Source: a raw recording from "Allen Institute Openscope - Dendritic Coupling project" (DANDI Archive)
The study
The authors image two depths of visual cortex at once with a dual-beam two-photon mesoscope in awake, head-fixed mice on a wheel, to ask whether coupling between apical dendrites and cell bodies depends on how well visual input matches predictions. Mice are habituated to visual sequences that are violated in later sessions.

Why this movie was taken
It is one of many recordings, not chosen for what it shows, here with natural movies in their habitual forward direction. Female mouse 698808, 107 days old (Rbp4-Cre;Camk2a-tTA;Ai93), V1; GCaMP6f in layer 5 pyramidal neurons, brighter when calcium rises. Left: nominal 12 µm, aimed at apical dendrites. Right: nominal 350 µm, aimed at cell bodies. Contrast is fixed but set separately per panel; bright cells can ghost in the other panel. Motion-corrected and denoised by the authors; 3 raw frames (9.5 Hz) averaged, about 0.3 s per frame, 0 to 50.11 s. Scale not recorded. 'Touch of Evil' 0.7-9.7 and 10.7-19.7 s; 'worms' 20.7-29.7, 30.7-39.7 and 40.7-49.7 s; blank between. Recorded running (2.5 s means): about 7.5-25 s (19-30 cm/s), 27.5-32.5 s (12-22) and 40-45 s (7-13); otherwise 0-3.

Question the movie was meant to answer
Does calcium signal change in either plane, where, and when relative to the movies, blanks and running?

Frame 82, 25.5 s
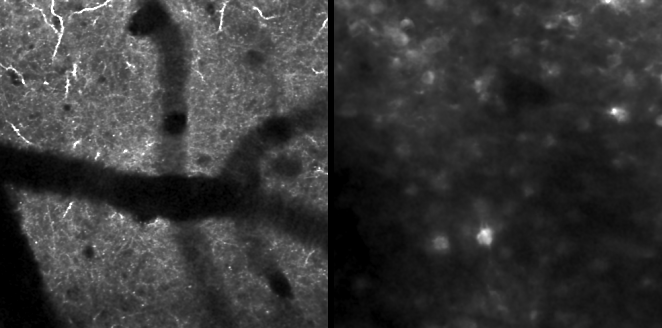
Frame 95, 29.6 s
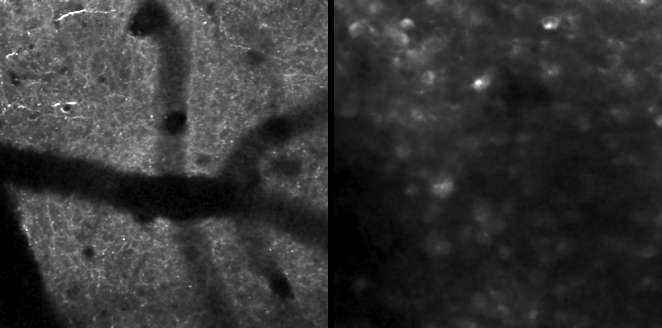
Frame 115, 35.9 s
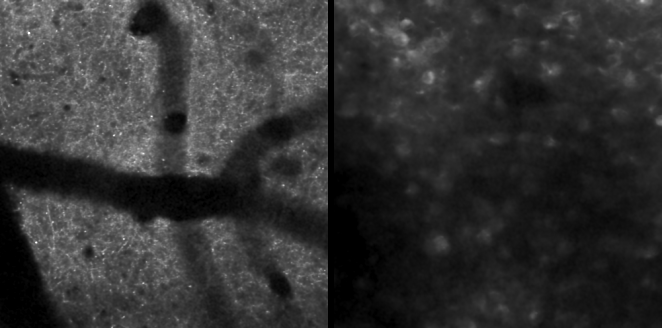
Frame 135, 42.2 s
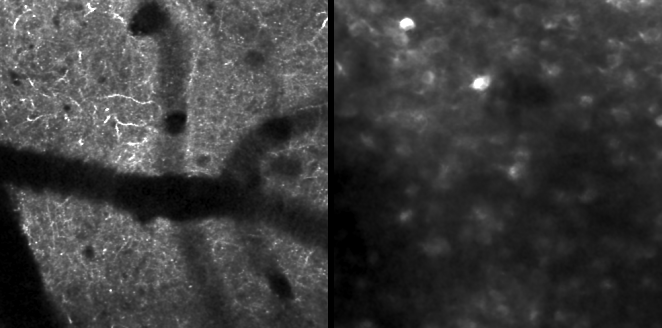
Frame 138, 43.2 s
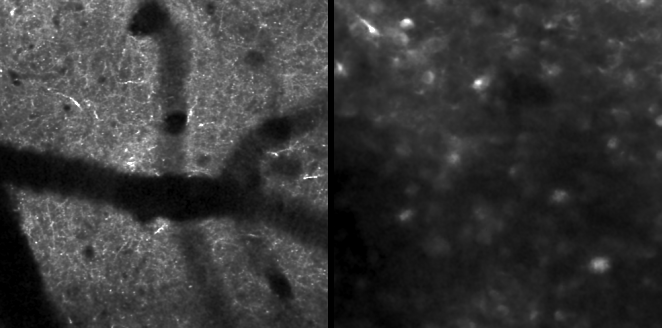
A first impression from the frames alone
Responses weaken in the second showing of worms and recover in the third, which simple adaptation does not predict. Seen: the opening tuft rise is small at 31.2 s (under 2% of the plane against about 5% at 22.1 and 42.2 s). A far-side soma lit at 22.7-23.3 and 42.9-44.1 s is not evident at 32.8 s. Tuft segments near the large vessel and the side vessel that are lit at 22.7 s reappear near 42.9-43.2 s, and were not seen at 32.8 s. Running was recorded until about 32.5 s at 12-22 cm/s, faster than in the third showing. Inference: neither repetition nor running speed orders the three responses, so another internal state may gate both compartments.

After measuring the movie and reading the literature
Weak second movie showing, mostly when running stopped
In one mouse shown the same nine-second film three times in a row, deep visual-cortex cells and their upper branches responded weakly the second time and strongly again the third, and most of the dip fell where the mouse was recorded as not running, though this one clip cannot show that running caused it.

What cannot be tested comes first: frame-rate running, pupil, gaze and many repeats are absent, so no cause is shown. This is one dip in one clip of one mouse, and the one other triple showing (same mouse, another film) has none (0 of 1).

Seen: in the second of three worms showings both planes were weakest. Without selecting any cells, showing 2 was the lowest of three in 62 of 64 image tiles in the tuft plane and 61 of 64 in the soma plane. Strong sites lit in the three showings numbered 317, 68 and 266 of 470 (tuft) and 91, 31 and 83 of 142 (soma). A far-side cell body fired in showings 1 and 3 at nearly the same clip time and was flat throughout showing 2.

Recovery is partial by element. Sites lit in both 1 and 3 peaked within 0.7 s of each other in 40 of 125 tuft sites (shuffle limit 32) and 25 of 43 soma sites (limit 14). The vessel-side tufts relit, but peaked later.

The first reader set running aside because the second showing began at 22 cm/s. Yet recorded running drops to zero at 32.5 s, and activity above the pre-onset level vanishes at just that point: before it the mean tuft rise was 3.1, 2.2, 2.8; in the next second 3.4, 0.0, 3.7. Log running follows activity across the clip (r 0.79 tuft, 0.65 soma), and a line fitted on the preceding film predicts the tuft dip.

Against this: speed among running bins predicts nothing (r about -0.1), soma correlation within worms is not significant (p 0.075), the tuft peak is halved while running is still recorded, the soma plane is overpredicted in every bin of showing 2, and showing 1 stays active at 3 cm/s. In rec_15985681 running does not predict activity. A stationary mouse also varies strongly between repeats. So the reader is right that neither repetition nor mean speed orders the showings, but a state separate from running is not established.

Processing: averaging three frames and the authors' denoising can smear timing by a few tenths of a second and hide weak events, but should not depress one showing out of three in nearly all tiles. Focus and shifts were stable. Crosstalk could inflate agreement between planes. The 50 s excerpt and 2.5 s running bins could make a chance coincidence look meaningful.

Nearest opened paper: PMC9481246, where movie-repeat similarity in V1 depends on pupil and running; PMC11575896 and PMC6974354 cover shared gain and layer 5 locomotion effects. What remains is one illustration in both layer 5 planes, not a new principle.

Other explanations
1. A shared internal gain or arousal state beyond running (about 35% that it contributes; can coexist). For: the early tuft deficit at 22 cm/s, soma residuals, strong repeat changes in a stationary mouse. Against: no pupil or face data; the plane correlation of 0.89 may include crosstalk or neuropil.
2. Simple repetition adaptation as the main cause (about 5%). For: 2 is below 1. Against: 3 recovers; 'Touch of Evil' rises on repetition (1.7 to 4.6 tuft); flower does not decline in rec_15985681.
3. Focus or motion (about 3%). Against; other somata still lit in showing 2.
4. Running-onset bursts raising showing 3 (about 30% as contributor). For: bursts at 42.2 and 44.1 s are near renewed running; most shared tuft sites are not time-locked (40/125). Against: time-locking still exceeds shuffle in both planes.
5. Different gaze between showings: untested.

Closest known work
Nearest: PMC9481246 (opened in part): similarity of V1 responses to repeats of one natural movie falls as pupil and running change. Differs: spikes, no tuft plane.
PMC11575896 (opened in part): trial-to-trial shared gain in mouse V1, higher when running. Differs: gratings, spikes.
PMC6974354 (opened in part): layer 5 activity, tuft and soma, rises with locomotion, coupling unchanged. Differs: single cells, gratings or darkness.
PMC8397750 (opened in part): movie-locked V1 episodes with variable gain. Differs: layer 2/3, across weeks.
PMC4534383 (abstract only): shared multiplicative and additive variability.
Left as new: only one instance showing both layer 5 planes together across three natural-movie repeats; no new principle.

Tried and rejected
Dating the stop from image jitter: jitter does not track running (r 0.18, 0.11). Whole-frame pattern correlation: mostly below the broad off-diagonal limit. Per-showing seeds of a check hit the cap of 80 each, so their counts cannot be compared; replaced by uncapped sites. In a check showing-2 tuft sites recurred in showing 1 above null but not in showing 3 (0.65, null maximum 0.72), and showing-3 tuft sites did not recur in 1 above null maximum (0.50, 0.65). So my earlier argument that showing 2 is a selective rather than a scaled response is withdrawn to 'not settled'. An earlier seed count found opening sites active in both 1 and 3 at 33 against 21.6 by chance (tuft), 46 against 32.2 (soma). Linear running: tuft prediction 1.71 for showing 2 and 1.67 for 3, so mean speed does not separate them. Ghost check of the far soma: left-panel slope 0.024, small but not zero (r 0.44).

